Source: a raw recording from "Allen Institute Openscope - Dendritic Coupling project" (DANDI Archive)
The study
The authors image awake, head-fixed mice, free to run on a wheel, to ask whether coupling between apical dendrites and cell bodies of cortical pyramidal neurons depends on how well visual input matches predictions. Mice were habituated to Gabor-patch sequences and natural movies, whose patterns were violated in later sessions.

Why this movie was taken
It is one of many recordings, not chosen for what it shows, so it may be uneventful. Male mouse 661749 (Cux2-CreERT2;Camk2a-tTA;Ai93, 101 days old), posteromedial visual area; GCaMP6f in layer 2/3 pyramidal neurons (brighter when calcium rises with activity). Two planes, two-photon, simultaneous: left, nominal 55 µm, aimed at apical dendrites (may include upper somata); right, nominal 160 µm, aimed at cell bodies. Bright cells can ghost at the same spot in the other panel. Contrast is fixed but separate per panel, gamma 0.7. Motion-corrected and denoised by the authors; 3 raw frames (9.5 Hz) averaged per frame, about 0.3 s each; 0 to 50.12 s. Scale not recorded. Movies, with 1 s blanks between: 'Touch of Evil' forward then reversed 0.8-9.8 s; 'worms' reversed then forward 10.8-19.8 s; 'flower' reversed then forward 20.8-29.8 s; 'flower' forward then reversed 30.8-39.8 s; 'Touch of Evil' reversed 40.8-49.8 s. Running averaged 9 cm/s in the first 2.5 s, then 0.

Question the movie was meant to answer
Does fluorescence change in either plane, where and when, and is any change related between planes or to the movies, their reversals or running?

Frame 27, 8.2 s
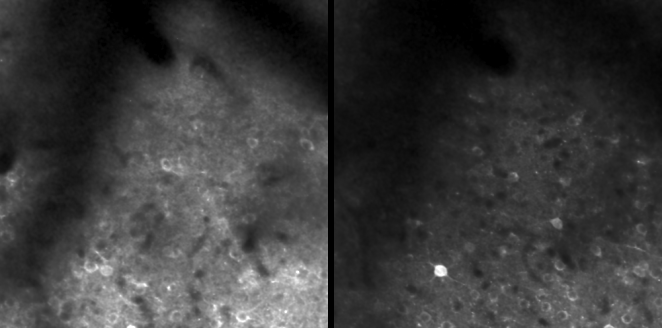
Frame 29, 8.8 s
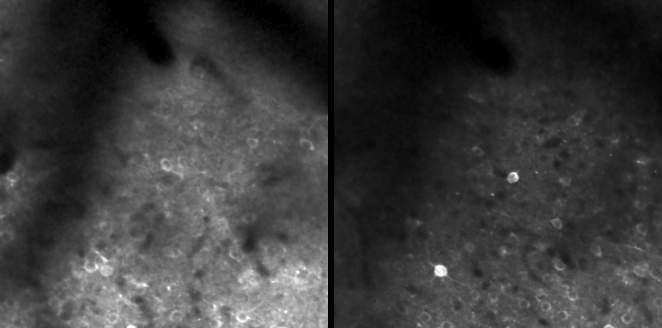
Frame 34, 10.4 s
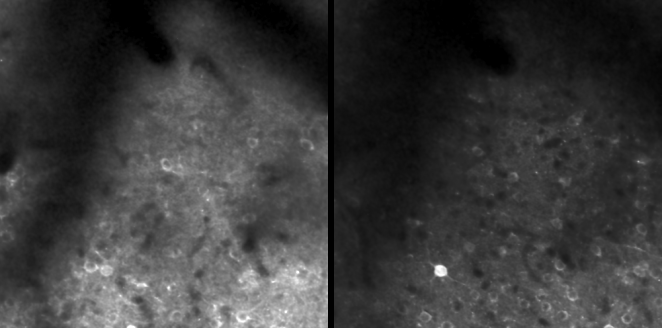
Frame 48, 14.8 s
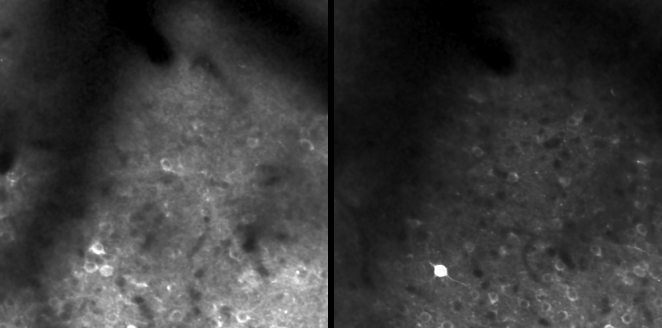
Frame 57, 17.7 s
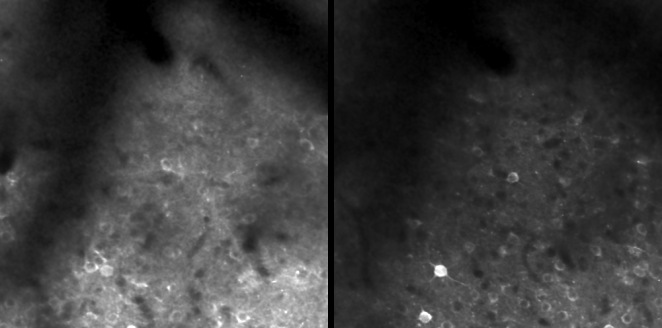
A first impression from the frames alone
A firing order recurs in two reversed 'Touch of Evil' passes but not at mirrored times of the forward half. The 6.0 s neuron, then a small ring, then the rounder soma with its partner fire at 5.7, 6.6 and 7.9 s and again at 45.7, 46.7 and 47.6 s. For the same images to be playing, the first clip must run forward and then back through the same segment. In that case each image also appeared earlier in forward order, near 4.9, 3.7-4.0 and 2.7 s, and the notes report none of these cells firing then. The responses would therefore depend on image order or direction and not on the pictures alone. This is an inference from two reversed passes and one forward pass, and the mouse ran during the first 2.5 s.

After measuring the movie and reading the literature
Three cells repeat their order in reversed film
Three nerve cells in a mouse's visual cortex lit up in the same order, at nearly the same times, in two showings of a reversed film, but the recording cannot show whether they care about the direction of play.

The tests that order dependence needs, the frame table and repeated forward passes, cannot be run here, and the claim that the cells are silent in forward play came out false as written. What is left is a recurrence.

Three of three named deep-plane cells fire in the same order in two of two reversed 'Touch of Evil' second halves. Neuron A starts at 5.67 and 45.71 s, a small ring at 6.62 and 46.65 s, and a rounder soma, B, at 7.57-7.88 and 47.60 s, close to the 127-frame clip interval. The two halves correlate at 0.53 against a shuffled mean of 0.06, and not with the other half of the reversed clip (0.08). But removing the named cells leaves no match. Counted over all 63 distinct sites, three recurring cells are only mildly unusual, p 0.06 to 0.10. The shallow partner repeats marginally.

The contrast with forward play is weak. A fires at 1.26-1.58 s and the ring at 1.58 s, in forward play and in the same order; B rises around movie onset, while the mouse ran. A also fires in a blank at 40.35 s, and B during 'worms'. A bursts so soon after the midpoint that its mirrored time nearly coincides with the burst. Only the ring and B bear on direction, each missing in one forward pass. Of the 5 and 6 cells active in the two matched reversed halves only 3 recur, so one miss says little.

The inference also needs the reversed half to replay the forward half's images. The record gives neither frame order nor switch time. I tried to infer it from mirror symmetry of activity; results pointed both ways, and the test reached p 0.05 in 8 of 42 pairs of different films, so I discard it.

Motion, duplicated frames and crosstalk do not explain the events. Averaging and denoising could hide weak forward responses, and the 50 s excerpt limits the comparison to one forward pass.

Seen: matched timing in three cells. Inferred: tuning to moments of the reversed film, about 65-70%. Untested: cause and direction preference, about 18%. Sparse, precisely timed responses to this film are known in mouse V1 (PMC8397750), and greater modulation by continuous than scrambled order is known in AM-PM (PMC10619982). I found no paper from this dataset. A test would compare all repeats of both directions with the stimulus table.

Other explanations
These are not mutually exclusive, so they do not sum to 1.

1. Order- or direction-dependent response, about 18%. For: the ring and B have no onset at most mirror times. Against: one forward pass; all three cells brighten in or at the start of forward play; A is uninformative, since with 0.3 s latency its mirror response (5.53 s) is within a frame of its burst (5.67 s). Only 2 cells bear on it.

2. The reversed half did not replay the forward half's images, about 35%. If each half was reversed in place, the 40 s recurrence survives but no mirrored images exist in clip 1. The record does not decide. Mirror similarities pointed both ways (this movie 0.52, flower 0.26, rec_15984994 worms 0.28 for in-place; rec_15985595 flower 0.11 for a palindrome), but the test gives false positives and the 0.52 rests on A alone (0.11 without it).

3. Poor trial reliability, with running and movie onset altering the forward pass, about 50%. For: of 5 and 6 cells active in the two matched reversed segments only 3 recurred, and they were chosen because they did.

4. Coincidence or a spontaneous fixed-order group, about 25-30%. For: cell-count p 0.06-0.10; A and the ring also fire in order at 1.26-1.58 s; A fires in a blank. Against: all lags near the clip interval; A at 40.35 s was not followed by the ring or B in that half-clip.

5. Artefact, under 5%. Motion, splice and crosstalk: cell shapes are kept, no frames are duplicated, and ghosts of A and B are weaker and in place. Processing: the clip is raw frames motion-corrected and denoised by the authors, averaged by 3, one fixed contrast. Averaging blurs timing by about 0.3 s and could hide short or weak forward responses; denoising could suppress small events; neither would create matching events 40 s apart in separate cells. The 50 s excerpt does limit the passes to two reversed and one forward, which could by itself produce the apparent contrast.

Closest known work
Nearest: PMC8397750 (opened): repeated 'Touch of Evil' clip, two-photon imaging, mouse V1; neurons respond in sparse episodes precise in time but variable in gain. Same: film, calcium imaging, time-locked sparse responses. Differs: V1, and forward play in the passages read. Left as new: only that three PM cells do so in a reversed pass.
PMC10619982 (opened): continuous against scrambled film in LGN, V1, AM-PM and hippocampus; 97% of thalamo-cortical cells film-tuned; continuous order modulates activity more in every area, and some visual responses to scrambled film can be rearranged to resemble the continuous one. Same: tests image order, includes PM. Differs: spikes, scrambling rather than reversal.
PMC10860604 (opened): pattern violations in mouse visual-cortex somata and distal dendrites; differs in stimuli.
PMC12975128, PMC3598900 (search results only, not opened): film reconstruction from mouse V1; modelling of direction selectivity.

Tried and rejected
- Mirror test of film structure, first with and then without the junction: rejected. Pairs of different films, where no mirror match is possible, reach p 0.05 in 8 of 42 and p 0.01 in 2 of 42 (only the 90 most variable ROIs in the two larger movies). The same caution applies to weak same-order values from that shuffle.
- Frame-by-frame population matrices and half-against-half tests: conflicting.
- 'ToE' reversed, half against half in clip 5: r 0.13, p 0.06, so the two halves are not clearly unrelated.
- rec_15985330, same mouse: few events (23 ROIs, 39 event frames), frequent running in the record, and its average image looks like different tissue.
- Crosstalk as the source of the partner: rejected on position.

